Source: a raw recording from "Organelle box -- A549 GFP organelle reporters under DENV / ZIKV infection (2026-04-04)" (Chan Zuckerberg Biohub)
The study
Live A549 human lung adenocarcinoma cells, each well carrying one GFP-tagged organelle marker, were imaged in 3D every 6 hours on a spinning-disk confocal, either uninfected or infected with Dengue or Zika virus. For this marker there is one well per condition and nine fields per well; fields of one well may overlap and are not independent replicates.

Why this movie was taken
It is one field of the uninfected control (well C4), for comparison with the infected wells (C5 Dengue, C6 Zika). No virus is present here. Left panel: GFP-tagged RPL36, a marker for ribosomes, as the archive's maximum projection, which may not span the cells' whole depth. Right panel: the same field in label-free phase, reconstructed from brightfield, one plane. Both are grey; 0.352 µm per pixel. There are five frames, at 0, 6, 12, 18 and 24 h after the first; cells can move, divide or detach unseen between them. Contrast is fixed across this marker's movies; GFP is reduced in size and shown with gamma 0.7, so the brightest parts can saturate. Bleaching, drift and focus were not corrected. The field was not chosen for what it shows.

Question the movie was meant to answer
Without infection, do the distribution and brightness of GFP-RPL36, and the number, shape and position of the cells, change over 24 h, and if so how?

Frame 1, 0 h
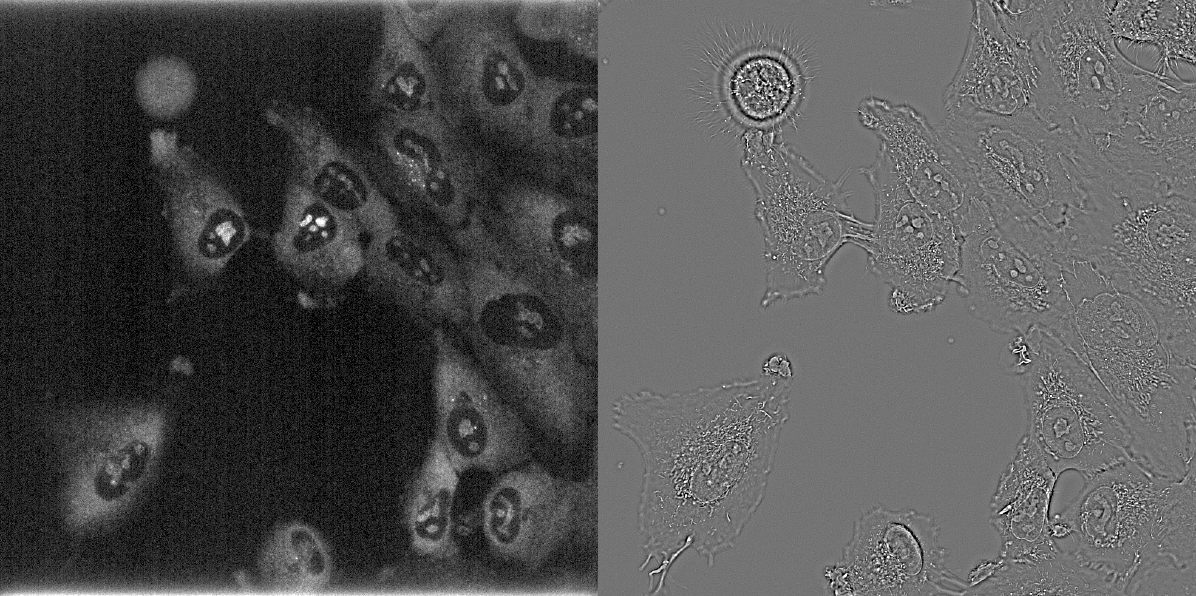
These A549 lung epithelial cells are running ordinary ribosome production, and GFP-RPL36 marks both ends of that pathway. RPL36 is a 60S subunit protein: from other work, it is made in the cytoplasm, imported into the nucleus and built onto rRNA in the nucleolus, and the pre-60S particles are then exported for translation. Here the interphase cells show compact, irregular nucleoli in a dark nucleoplasm, surrounded by diffuse cytoplasmic signal. That fits a protein held on rRNA in nucleoli, a nucleoplasm kept nearly empty, and a large cytoplasmic ribosome pool. In HeLa cells, tagged RPL27 of the same subunit concentrates in nucleoli quickly, and unassembled copies are degraded in the nucleoplasm (PMC1885954). GFP alone cannot separate assembled from free RPL36. Two neighbouring cells at the edge of the sheet have much brighter nucleoli than the rest, so reporter level or assembly load differs between cells.

The cells form a near-continuous sheet bordering open substrate, which takes up about a third of the field. There a lone cell spreads a broad, thin lamella and two others stay joined by fine strands. One cell, about 21 µm across, has rounded up on radial retraction fibres, with even GFP and no visible nucleus or nucleoli. It is probably in mitosis, when the nuclear envelope and nucleoli disassemble, but a detaching or dying cell could also look like this.

The series will test how stable this arrangement is over 24 h without virus, the baseline for the Dengue and Zika wells.

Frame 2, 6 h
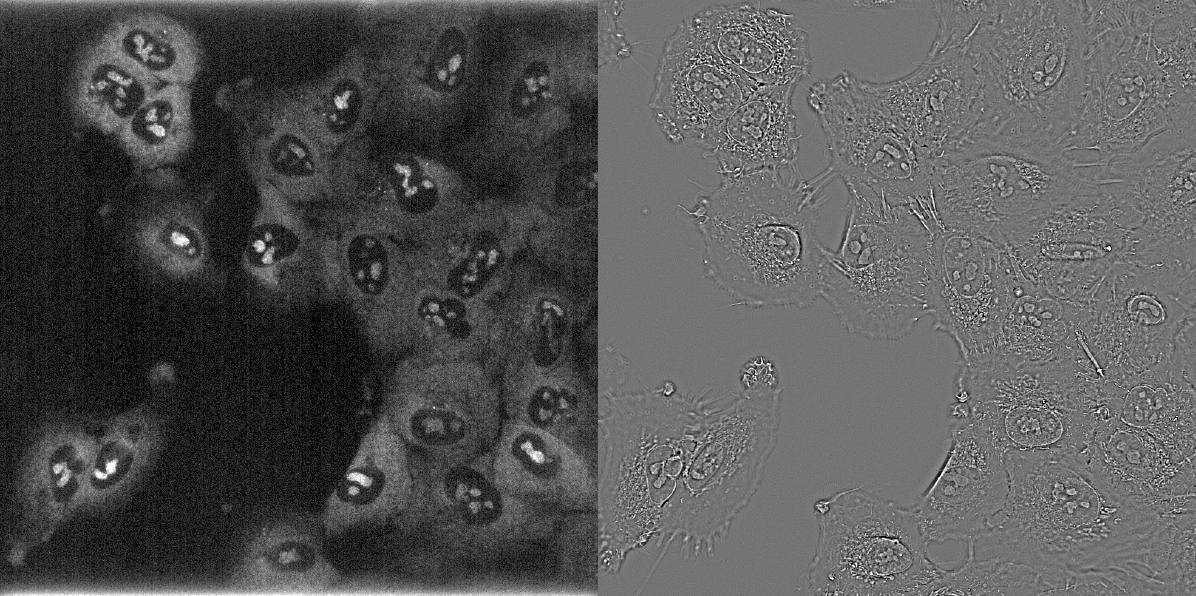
The sheet is growing and closing the gap: cells divide, spread and shift position, and bare substrate falls from about 36% to 21% of the field while ribosome assembly continues. About 16 visible nuclei have become about 23, through division and probably migration, since new lamellae also enter from beyond the open edge. The rounded cell is gone, and three closely packed, flattened cells with nucleoli now occupy its place. This strengthens the mitosis reading over death, with nucleoli re-forming within 6 h as daughters re-entered interphase. Three could mean a tripolar division, known in other lines (PMC13325660), or two daughters plus an arrival. All three nuclei are about as large as other interphase nuclei, so a tripolar split would need an unusually DNA-rich parent; the 6 h gap hides which. The lone spread cell is likewise now two abutting cells, probably sisters, though one may have crawled in.

GFP-RPL36 keeps its bright nucleoli, dark nucleoplasm and diffuse cytoplasm. Nucleoli look brighter in more cells, including the abutting pair, perhaps from greater assembly or reporter expression, but focus could contribute. One of the strand-linked cells has spread a rounded lamella while keeping contact with the sheet, whose margin stays active without virus.

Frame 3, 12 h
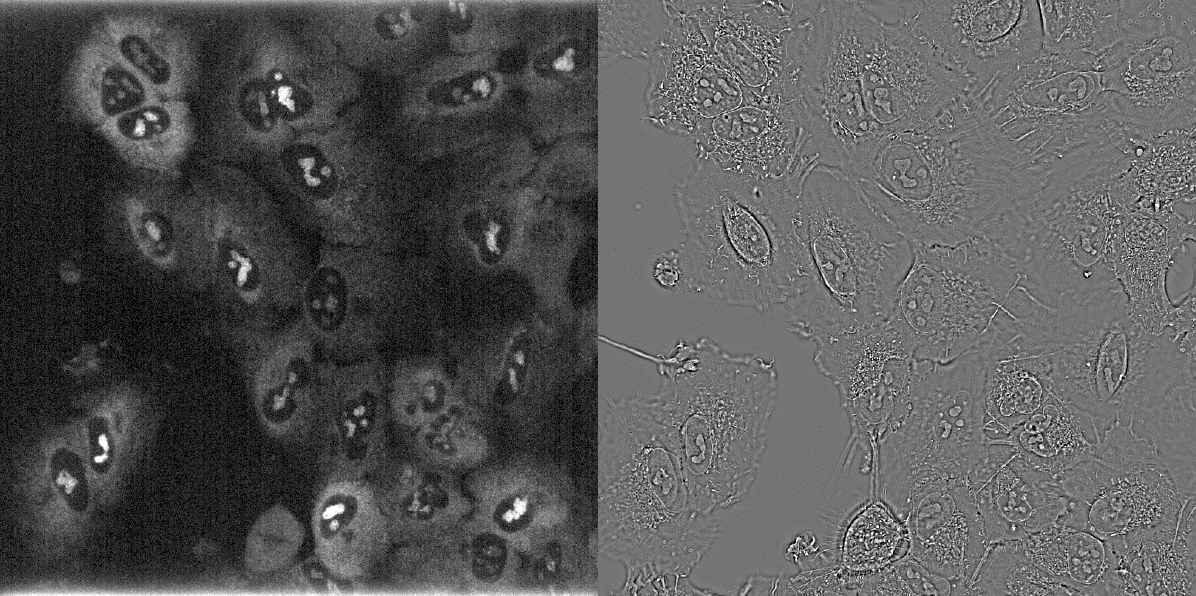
The sheet keeps proliferating and advances into the gap, leaving about 10% of the field bare, and several steps of the division cycle now show. A broad, flat cell inside the sheet has been replaced by two compact neighbours with brighter cytoplasm and small, lobed nuclei. They are probably its daughters in interphase: their fairly faint nucleoli fit ribosome assembly restarting, and their brighter GFP-RPL36 cytoplasm probably reflects thicker, still-contracted cells rather than more ribosomes. A second pair, beside small gaps at the edge of view within the sheet, looks earlier: each cell has a dim, mottled nucleus whose GFP rises no higher than the cytoplasm. They are probably sisters whose nuclei have re-formed but whose nucleoli have not.

At the lower margin, a cell that was spread with a clear nucleus has probably become the round one on retraction fibres, with no nucleus or nucleoli. A narrow band about 8 µm long crosses its middle with GFP roughly 35–40% below the cytoplasm, as expected where an edge-on metaphase plate excludes ribosomes. This makes mitosis the likely reading, with 18 h as the test.

The margin's cells have moved toward the isolated pair while the three-cell cluster stayed put, so this is migration rather than stage drift. Most interphase cells keep the same GFP pattern, but nucleoli dim in some cells and stay bright in others. In two cells of the cluster nucleolar GFP falls while phase still shows nucleoli, so the structures persist. The 6 h brightening was therefore not a uniform trend; cell-cycle stage, reporter level or focus could contribute.

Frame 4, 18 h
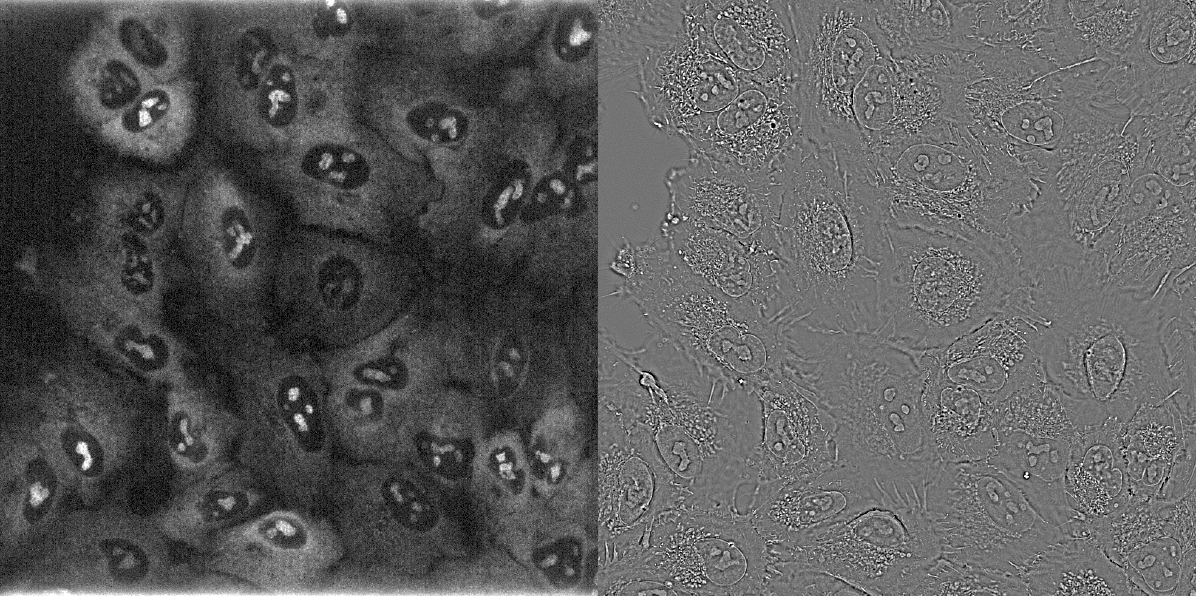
The cells have closed most of the remaining gap by migrating, spreading and dividing, and only about 2% of the field is still bare. The sheet now meets the formerly isolated pair, and diffuse GFP-RPL36 cytoplasm covers most of the once-bare substrate; the upper-left edge stays open. The pair and the three-cell cluster moved little, so the sheet did most of the advancing. Visible nuclei rise from about 27 to 33, though arrivals could contribute.

The round cell with the plate-like band has gone, and flattened cells with nuclei and nucleoli lie nearby. This favours completed mitosis over death, but the 6 h gap prevents tracing its daughters. Where two cells at the edge of view had mottled nuclei without nucleoli at 12 h, two neighbours now have dark nucleoplasm and nucleoli more than twice as bright. If these are the same cells, nucleolar assembly resumed within one interval. The compact pair inside the sheet, if followed correctly, has changed less: one nucleus is now a smooth oval, but its nucleoli are only slightly brighter. At the margin, two neighbouring nuclei with weak nucleoli have replaced one, probably another division.

Interphase cells keep the same GFP distribution. One broad cell's nucleoli stay dim from 12 to 18 h while its neighbours' stay bright, suggesting lasting differences in reporter level or assembly, although focus could contribute.

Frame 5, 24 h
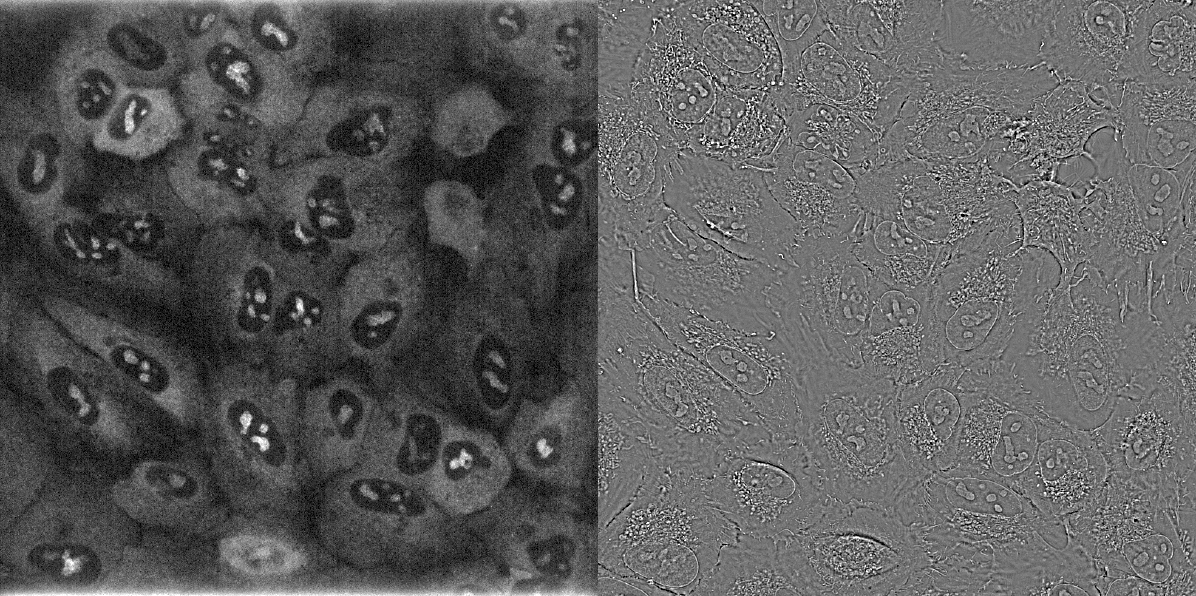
The cells have closed the last open edge, where an interphase cell now fills bare substrate, while division continues within the sheet. Two neighbouring cells have nearly even GFP-RPL36, no bright nucleoli, and curved margins with strands across the small gaps between them. Each holds a small, mottled patch with GFP roughly 40–45% below its cytoplasm, probably a nucleus already re-formed. They are probably sisters in early G1, before their nucleoli have re-formed. A bright, compact cell near the lower border still shows a nucleus around a blurred central bright spot, probably a nucleolus. It may be the bright-nucleolus cell seen there at 18 h, now taller and partly out of focus; rounding toward mitosis is possible, but the nucleus has not broken down. About 32 clearly nucleated cells plus these three is little more than the earlier 33.

One cell appears to hold about four small nuclei, several with their own nucleolus, ringed around a granular centre. A phase boundary suggests that the elongated nucleus beside them belongs to a neighbour. Nothing similar lay there at 18 h, so this probably reflects a division with chromosome missegregation, common in cancer lines, rather than apoptosis. Each fragment with a nucleolus presumably carries rRNA genes.

Three packed cells by the former gap stayed together, one keeping brighter GFP in nucleoli and cytoplasm than the others, which supports lasting cell-to-cell differences. The dim broad cell can no longer be traced. Over 24 h the uninfected cells filled the field, with no sheet-wide redistribution of GFP-RPL36.

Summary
These A549 cells keep making ribosomes while they divide, migrate and close gaps. GFP-RPL36 marks bright nucleoli in dark nucleoplasm within diffuse cytoplasm. From other work, this reflects nucleolar assembly of 60S subunits, export and a large cytoplasmic pool (PMC1885954).

At 0 h the sheet bordered open substrate, and a rounded cell had even GFP and no nucleoli. By 6 h three flattened, nucleated cells occupied its place, and a lone spread cell had become two, probably by division. At 12 h another cell had rounded at the lower margin, with a narrow GFP-poor band that is probably a metaphase plate. A compact pair with faint nucleoli had appeared inside the sheet, and another pair had dim nuclei without nucleoli. By 18 h the round cell was gone, and two cells with clear nucleoli lay where the nucleolus-free pair had been, which fits reassembly after mitosis. At 24 h the last open edge was filled, and two neighbours with faint nuclei but no nucleoli were probably new sisters. Mitosis was inferred from single states and before-and-after comparisons, never watched directly.

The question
The movie answers partly. In interphase cells the GFP distribution stays the same in all five frames; GFP without bright nucleoli appears only in rounded or probably newly divided cells (0, 12 and 24 h). Nucleoli look brighter in many cells at 6 h (the median rises by about a quarter), but later changes are mixed and cells vary widely. Small intensity trends remain unresolved, given possible focus, bleaching and saturation effects.

Cell number and position change clearly: visible nuclei rise from about 16 to 23, 27 and 33, then 32 plus three less clear cells. Bare substrate falls from about 36% of the field to 21, 10, 2 and 0%, so the gap closes from the start, fastest over the first 6 h. Two other fields of this well lose bare substrate too. Immigration cannot be separated from division. This is one field of one well.

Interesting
1. One division may have been tripolar: a round cell at 0 h was replaced by three packed cells at 6 h. Their nuclei are near normal interphase size, so the parent would have needed extra DNA; an arriving cell is as likely. A different cell at 24 h appears to hold about four small nuclei, which chromosome missegregation would explain better. Confidence is low for the first and moderate for the second. Imaging every 5 minutes with labelled chromatin and membrane would test both.

2. The three packed cells have similar nucleoli at 6 h. Later nucleolar GFP falls by about half in two of them while phase still shows nucleoli, and the third stays bright to 24 h, with brighter cytoplasm from 18 h. If they are sisters, reporter level or ribosome assembly diverged after division. The difference is clear; its cause, including thickness or focus, is not. Lineage tracking with full z-stacks, a volume marker and nascent-rRNA labelling would separate these.

3. Nuclei appear to re-form before nucleoli refill with GFP-RPL36, leaving a brief nucleolus-free state seen in pairs at 12 and 24 h. Recovery probably takes less than 6 h, as the edge pair from 12 to 18 h suggests, although the inside pair brightened little. Uninfected, newly divided cells could thus mimic a viral effect. Confidence is moderate. A cell-cycle reporter and frequent imaging would test it.

